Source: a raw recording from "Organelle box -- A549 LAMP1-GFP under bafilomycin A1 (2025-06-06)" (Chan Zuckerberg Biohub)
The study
Live A549 human lung adenocarcinoma cells, endogenously GFP-tagged at LAMP1 (a lysosome marker), were given bafilomycin A1 (5 or 50 nM), which blocks lysosomal acidification, or the vehicle DMSO, about 3 h or 20 h before spinning-disk confocal imaging. There are six conditions, one well each, with nine fields per well.

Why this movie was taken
It is one field of well 01, uninfected cells given DMSO 20 h before the first frame, the vehicle control for the 20 h drug wells. Top left: LAMP1-GFP. Top right: brightfield, one plane. Bottom left: nuclear stain (DAPI channel). Bottom right: merge, GFP green and nuclei magenta. There are only 4 frames, at 20, 21.65, 22.65 and 23.65 h after treatment; cells can move, divide or detach unseen between them. Scale 0.349 µm per pixel. GFP is a maximum projection that may not span the cells' whole depth. Fluorescence is reduced in size and shown at gamma 0.7 with fixed contrast; the brightest parts can saturate. Bleaching, drift and focus are uncorrected. Fields of one well may overlap and are not independent replicates. The recording was not chosen for what it shows.

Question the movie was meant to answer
How do the LAMP1-GFP signal, the nuclei and the cells look in vehicle, and does anything change across the four frames?

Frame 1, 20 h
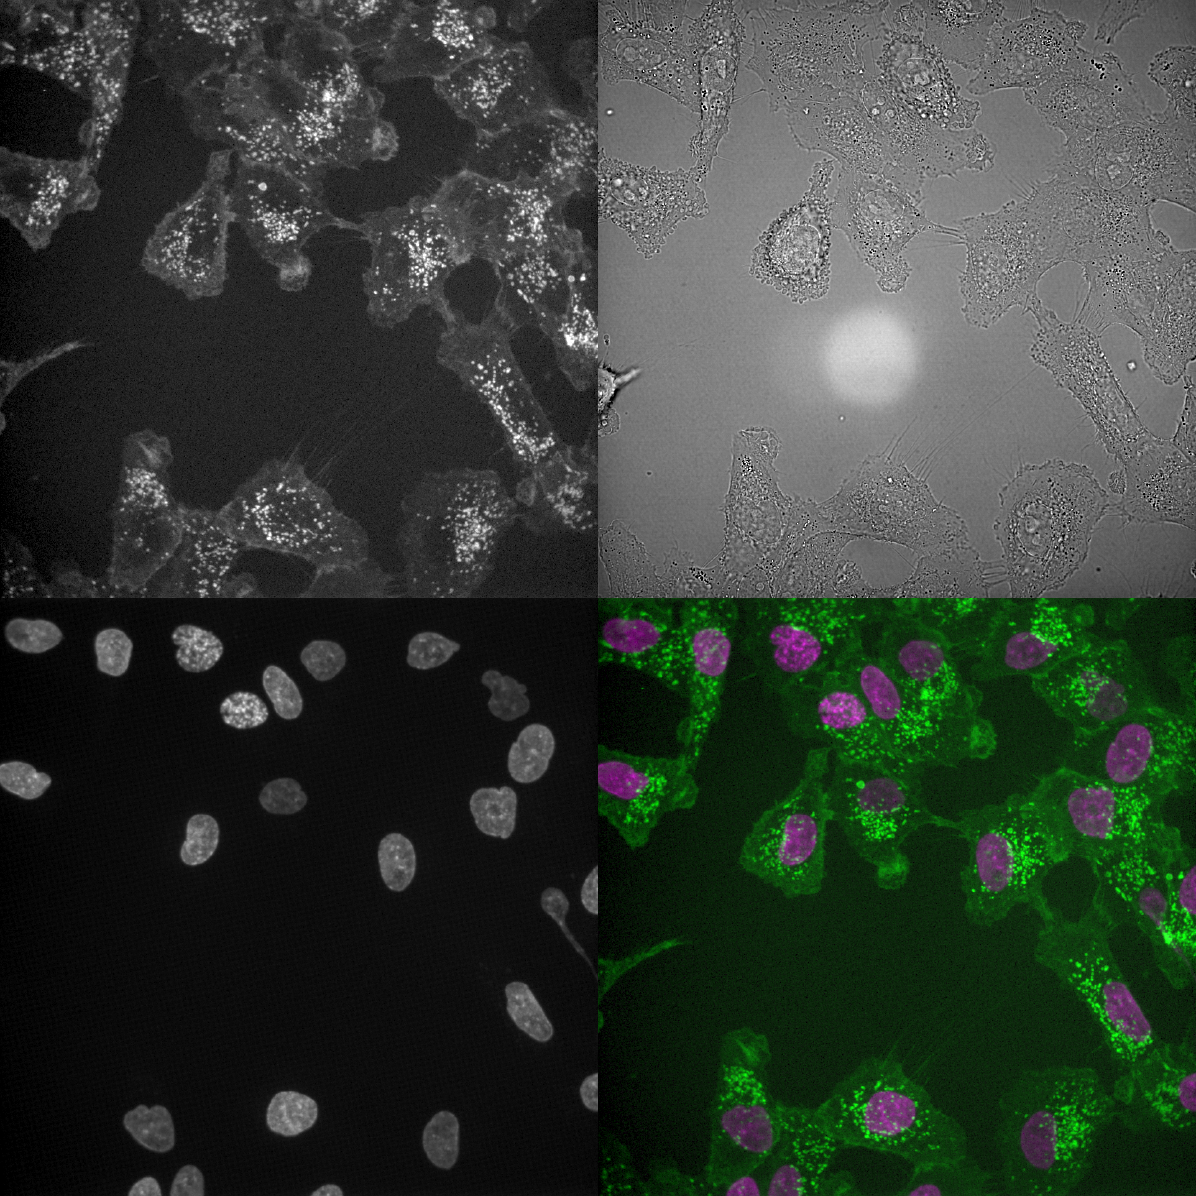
These A549 cells carry LAMP1-GFP on the membranes of late endosomes and lysosomes, the compartments where endocytosed and autophagic cargo is digested. The V-ATPase normally pumps protons into them to keep their hydrolases active, and bafilomycin blocks that pump. This well received only DMSO, so it shows the baseline for the drug wells; LAMP1 reports where the membrane is and how much there is, not its pH.

At 20 h the lysosomal system looks well populated and mostly finely divided. Each cell holds many separate puncta, often massed on one side of the nucleus and thinning outward, as expected if dynein and kinesin move lysosomes both ways along microtubules. Fainter LAMP1-GFP fills the cell outlines and even thin fibres, probably a surface or biosynthetic pool.

Most cells are spread and subconfluent, with ruffled margins and fine fibres that suggest adhesion and migration. A few are not: a compact cell beside the gap and a neighbour at the left edge are studded with small surface blebs, and another left-edge cell stands tall with one thin process. The vehicle cells thus already differ in cortical tension and spreading. Most nuclei are smooth interphase ovals, and none is clearly mitotic. Two neighbouring nuclei have coarsely speckled chromatin, perhaps nearing prophase or just variant in texture. One dim nucleus is lobed, and another small one trails a long DNA-stained thread, possibly a chromatin bridge from a faulty division. So vehicle cells already include some nuclear abnormality.

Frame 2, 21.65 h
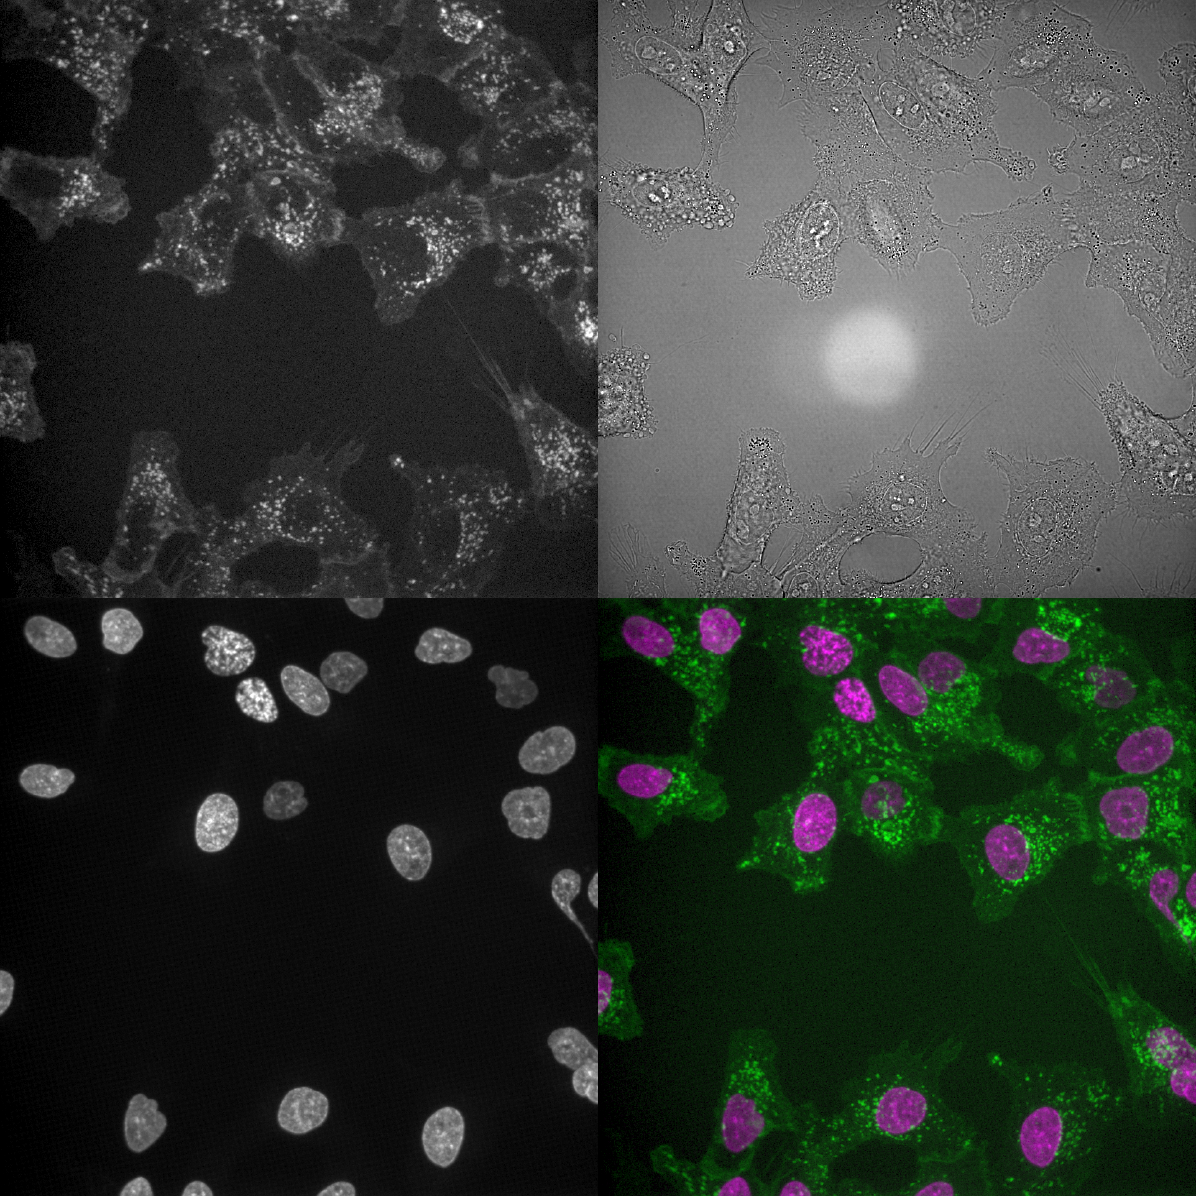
The vehicle cells keep migrating and reshaping without any visible division. The compact, blebbed cell beside the gap has flattened: its bean-shaped nucleus is now a smooth oval about 40% larger in outline, as expected when a spreading cell presses its nucleus flat. The tall cell at the left edge has also settled into a broad body, though its surface is still blebbed. The elongated cell at the right margin has pulled away from the cluster above and moved about a nuclear length, leaving straight, thin strands in its wake, probably retraction fibres still held at old adhesions. A flat cell in the lower-left corner has withdrawn and left a similar fan. The non-lobed dim-nucleus cell beside the gap has withdrawn its ruffled lobe and replaced a slender link to its central neighbour with broad contact.

LAMP1 compartments remain discrete and mostly perinuclear, rearranging as the cells change shape. Puncta are dimmer across the field by a quarter or more, while the nuclear stain is brighter and nuclear edges are equally sharp. Bleaching explains this more simply than lost focus or reduced LAMP1.

The two speckled nuclei remain intact and undivided, which makes prophase less likely than a persistent chromatin state, since prophase usually passes within an hour. The threaded nucleus also persists, so its DNA tail is a lasting abnormality rather than a brief anaphase bridge.

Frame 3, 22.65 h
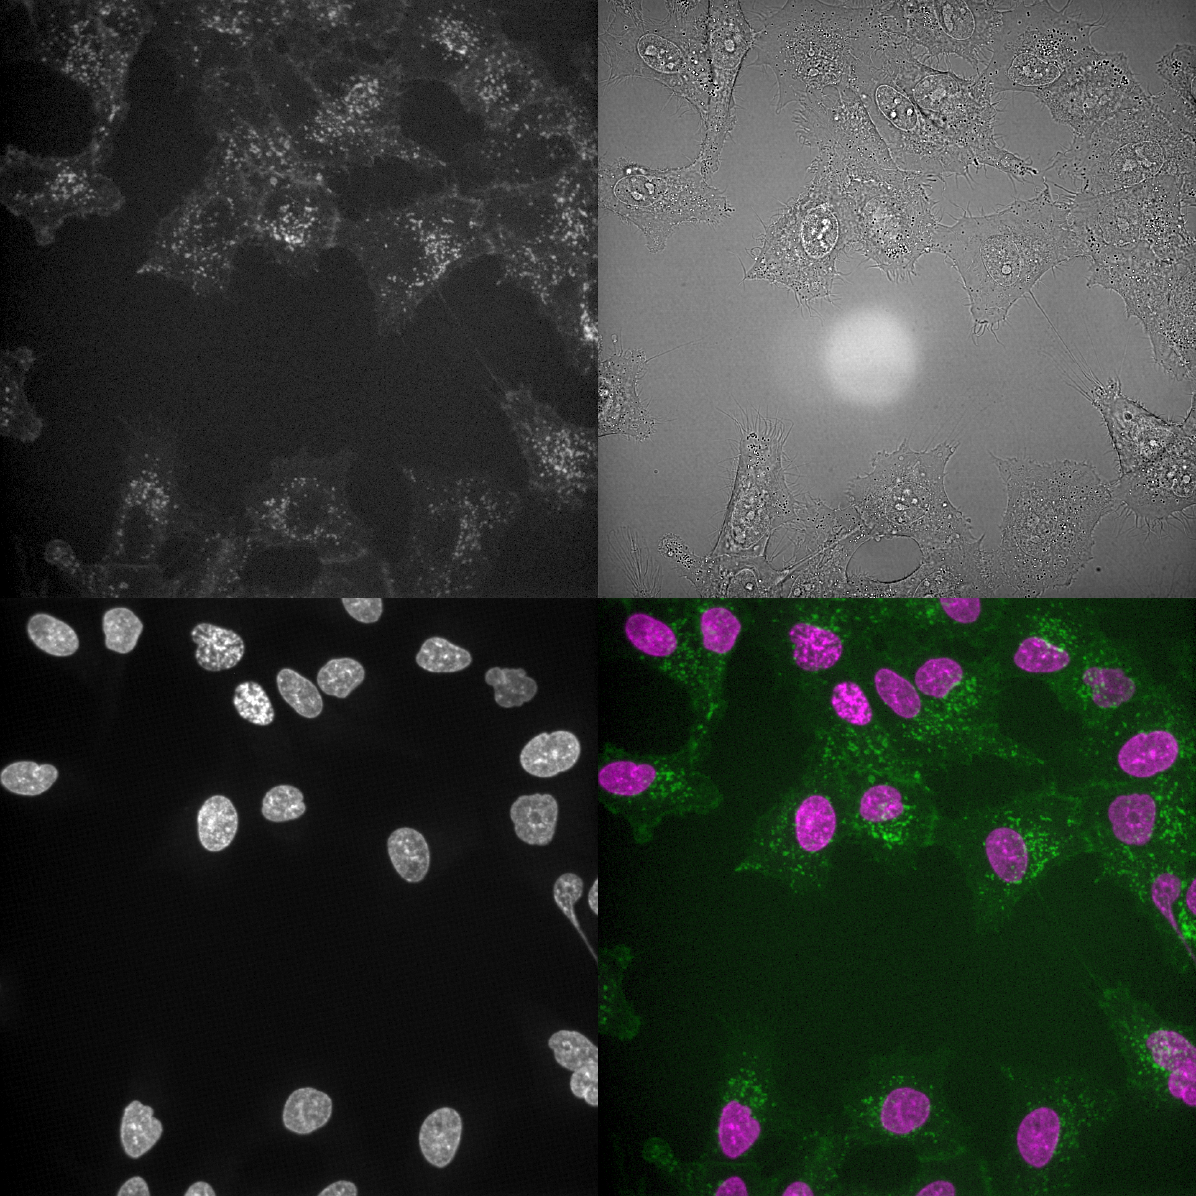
The vehicle cells change their surfaces and margins more than their positions, again without a visible division. The blebs that covered the left-edge cells have gone, and margins across the field now bear fringes of fine fibres. At the lower-left elongated cell these extend several micrometres beyond the edge seen an hour earlier. They are therefore not simply left by retraction from that earlier edge; filopodia, or an unseen advance followed by withdrawal, could make them. Nuclei moved by a median of only about 1.4 µm, but the left-edge cell has moved further out of view, taking its nucleus with it, and its upper neighbour's nucleus has shifted outward about 6 µm, roughly a third of its length. A thin strand links the right-margin cell to the central cell.

LAMP1 compartments remain separate and perinuclear, with no obvious swelling. Puncta and diffuse signal have dimmed in nearly all cells together without loss of nuclear sharpness, so bleaching is likelier than coordinated LAMP1 loss.

Several dim nuclei now stain nearly as brightly as their neighbours, whereas the lobed one lags. Uneven, slow dye uptake probably explains this, so their earlier dimness need not have meant less DNA. The speckled and threaded nuclei persist, further weakening prophase.

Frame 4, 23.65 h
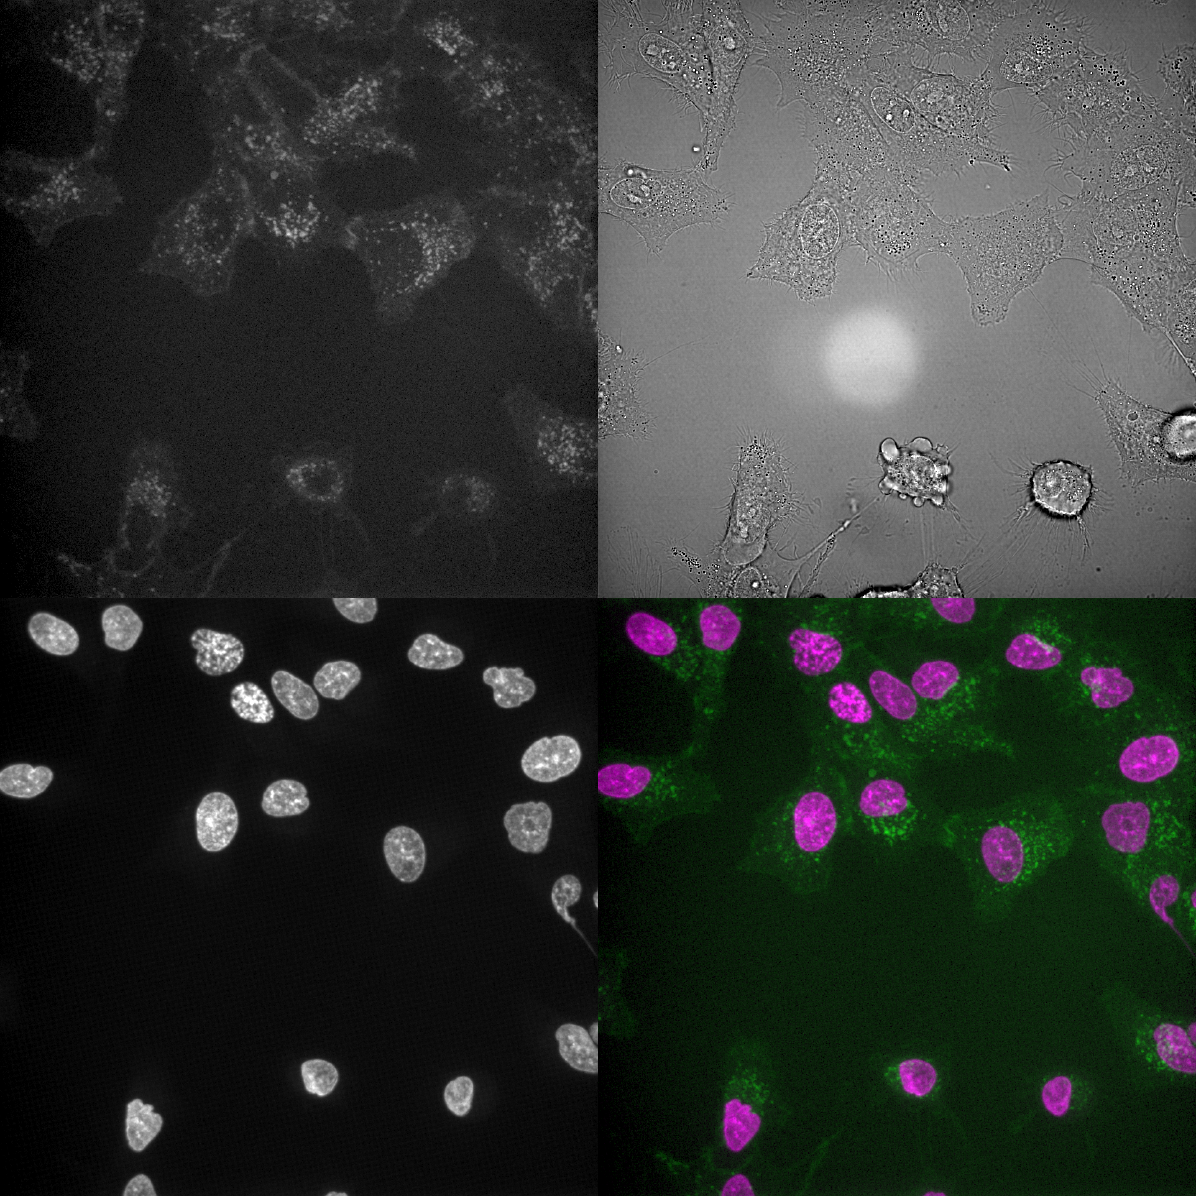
Several vehicle cells along the lower side of the field have abruptly contracted within the hour. The two broad, flat cells there are now compact: one is covered in blebs several micrometres wide, the other is rounded and tethered by retraction fibres, and their former contacts are drawn into strands. A neighbour at the right margin and another at the bottom edge also look rounded, while cells above stay spread.

Both fully visible nuclei have shrunk in outline, by about a third in the blebbing cell and a half in the rounded one, but remain single and bounded, without condensed chromosomes, so mitotic rounding is unlikely. Blebbing suggests actomyosin contraction pushing membrane off its cortex, probably early apoptosis or another stress response; in apoptosis, caspase-cleaved ROCK1 drives such contraction (PMC8087448). Without nuclear fragmentation or a death marker, death is unproven. Bafilomycin is not the cause here; imaging stress is possible.

Their LAMP1 compartments are crowded around the nuclei, probably carried inward as the cells contracted. Elsewhere puncta stay discrete but dimmer, still consistent with bleaching.

The lobed nucleus now stains nearly as brightly as its neighbours, supporting slow dye uptake. The speckled nuclei persist, arguing further against prophase. The threaded nucleus keeps its DNA tail, now thinner with a kinked neck, perhaps because tension along it has changed.

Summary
LAMP1-GFP marks late endosomes and lysosomes, where A549 cells digest endocytosed and autophagic cargo. It reports membrane amount and position, not pH. At 20 h most of these DMSO-treated cells were spread, a few were compact or blebbed, and each held many discrete LAMP1 compartments, mostly massed beside the nucleus, probably through balanced motor transport on microtubules.

By 21.65 h cells had migrated and reshaped: a compact cell flattened, and one elongated cell at the right margin left retraction fibres behind. After allowing for a small shift of the field, nuclei had moved at a median of about 2 µm per hour, then about 1.5, only a modest slowing. By 22.65 h surface blebs had gone and many margins were fringed with fine fibres, some reaching beyond the earlier edge, so filopodia as well as retraction are possible. LAMP1 signal dimmed in nearly all cells while puncta stayed separate.

By 23.65 h two broad cells at the lower side had contracted, one blebbing and one rounded on fibres, and their nuclear outlines had shrunk by a third to a half without visible mitotic chromosomes. Others at the margins also looked rounded. This is probably stress or early apoptosis, but unproven. No division was seen.

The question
Partly answered. The 20 h frame shows the vehicle baseline best: many small, separate LAMP1 puncta, mostly perinuclear, in mostly spread cells with largely smooth interphase nuclei and a few abnormal ones. Change does occur. LAMP1-GFP dims from 21.65 h onward while median nuclear stain nearly doubles by 23.65 h. Nuclear edges stay equally sharp, and both trends also occur in the four other DMSO and bafilomycin fields measured across the series, so bleaching and slow dye uptake explain them better than focus or lysosome loss. The clearest cellular change is contraction at 23.65 h. Bafilomycin cannot be its cause. It is not peculiar to this field: in three other fields of the well cells rounded or blebbed, in one of them nearly all by 22.65 h. The late frames are therefore a poor baseline. DMSO and imaging effects cannot be separated without untreated or unilluminated cells, pH readout or death markers.

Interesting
1. Late contraction tracks fading between fields. Several lower cells rounded or blebbed between 22.65 and 23.65 h while upper cells stayed spread. In another field of this well (001001), LAMP1-GFP had already faded about as far by 21.65 h as it did here by 23.65 h, and nearly all cells contracted an hour later. A larger light dose could explain both, especially since Hoechst-type dyes sensitise DNA to near-UV and violet light (PMC6392149), but neither the dose nor the dye is recorded here. The contraction is certain; the cause is not. Compare fields imaged only once, vary the light dose and omit the dye, and add a caspase-3/7 reporter and a membrane-impermeant dye.

2. Persistent speckled chromatin. Two neighbouring nuclei kept coarse speckles for 3.65 h without dividing. They could be sisters sharing a chromatin state, or cells held in late G2; prophase is unlikely. Persistence is clear, meaning is not. Stain for phospho-H3(Ser10), cyclin B1 and H3K9me3, and trace lineage.

3. A long-lived DNA thread. One small nucleus kept its stained tail in all four frames, thinner and kinked at the neck in the last, suggesting an unresolved chromatin bridge or a nucleus stretched by its cell. I am moderately confident it is nuclear DNA. Stain lamin, BAF and γH2AX, and image from the preceding division.

